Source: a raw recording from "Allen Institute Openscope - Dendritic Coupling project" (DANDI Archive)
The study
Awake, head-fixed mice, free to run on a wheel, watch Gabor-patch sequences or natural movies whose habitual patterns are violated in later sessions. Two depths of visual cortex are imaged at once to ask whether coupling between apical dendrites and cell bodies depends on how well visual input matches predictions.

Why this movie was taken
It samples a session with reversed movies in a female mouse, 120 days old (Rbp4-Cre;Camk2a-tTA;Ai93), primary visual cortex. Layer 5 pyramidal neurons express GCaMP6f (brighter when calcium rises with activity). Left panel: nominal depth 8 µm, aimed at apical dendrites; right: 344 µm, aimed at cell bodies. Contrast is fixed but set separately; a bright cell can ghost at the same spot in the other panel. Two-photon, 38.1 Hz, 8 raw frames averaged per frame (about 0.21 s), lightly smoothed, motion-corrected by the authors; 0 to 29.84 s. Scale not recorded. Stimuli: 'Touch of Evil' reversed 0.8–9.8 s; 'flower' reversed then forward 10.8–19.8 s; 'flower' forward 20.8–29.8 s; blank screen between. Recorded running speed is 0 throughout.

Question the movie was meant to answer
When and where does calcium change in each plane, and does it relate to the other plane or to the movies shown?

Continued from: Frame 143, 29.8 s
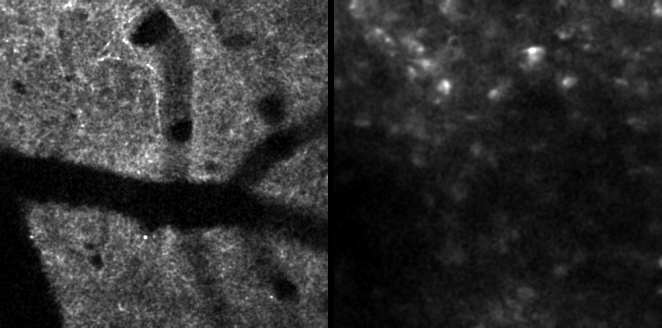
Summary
Layer 5 pyramidal neurons link deep cell bodies to tufts in layer 1, where, from other work, much feedback arrives. Somatic spikes and dendritic calcium spikes can both raise GCaMP6f signal. In this stationary mouse, layer 5 alternated between brief events shared across planes and sparse firing of single deep cells.

Nine events lit tuft branches, with some deep somata: near 0.6, 1.9, 4.2, 6.5, 8.0, 14.1, 20.0, 20.8 and 29.6 s. Whole branches often lit together, which suggests regenerative spikes, and most faded within a few tenths of a second. The 1.9 s event built up from 1.3 s, and the 20.8 s event held over several frames before activity passed to other branches at 21.2 s.

Between these events, individual somata fired strongly without a broad tuft burst, near 3–4, 11–12, 18.3, 24.8–25.4 and 26.5–27.7 s. Single short or thin branches also lit alone, as at 24.4 and 27.1 s. Deep processes often dimmed before their somata, as expected if thin dendrites clear calcium faster. Several seconds near baseline, as at 14.5–17.7 s, separated some events.

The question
The movie answers partly. When and where is fairly clear: brief, scattered tuft branches above, and single or few somata below. The planes are partly co-active: the area lit in each rises and falls together (rank correlation 0.64, more than any time-shifted pairing), yet somata flare without a broad tuft burst at 3.4, 11.8, 18.3 and 24.8 s. No branch can be traced to a soma, so this is not a measure of coupling within cells, although the asymmetry resembles that reported within V1 layer 5 neurons (PMC6974354). Ghosts explain compact tuft-plane spots at 3.4, about 11 and 18.3 s. Vessel outlines stay constant through the bursts examined, so a focus shift is not evident.

The movies show no clear effect here. Events occur in blanks (0.6, 20.0–20.6 s) and in all clips. Activity 0.5–1.1 s after the first onset, at 10.9–11.8 s and at 21.0 s could be onset responses, but one presentation of each cannot exclude chance.

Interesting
1. Neighbouring deep cells fire strongly and independently. One cell of the bright pair fires near 3, 9 and 11 s under two clips, the cell beside the pair at 11.6 and 18.1 s within one clip, and a third at 19.1 and 24.8 s, while the pair's other member stays mostly steady until 14.1 and 27.5 s. None has a broad tuft partner. Their spikes may fade before the tuft, or their tufts may lie outside the field. Confidence is good for the identities, low for the cause. Tracing each cell to its tuft could test this.

2. Many tuft branches are lit at 7.8 s, about 0.2 s before most deep somata peak, but at 6.3 s a soma peaks before the broad tuft signal and at 14.1 s the planes rise together. Some events may begin in dendrites, yet slower somatic calcium rise (PMC6974354) or unrelated cells could explain it. Confidence is low. Faster imaging of sparsely labelled, traced neurons, with layer 1 input silenced, would test it.

3. Three of nine bursts fall in the brief blanks here. In two earlier sessions of this mouse, tufts were nearly quiet just before most clip onsets and lit up about 0.5–1.1 s after nine of ten. Onset locking may have weakened with experience or arousal state, or this half minute may be unrepresentative. Confidence is low, with only three onsets. Counting bursts around every clip in the full recordings would test it.

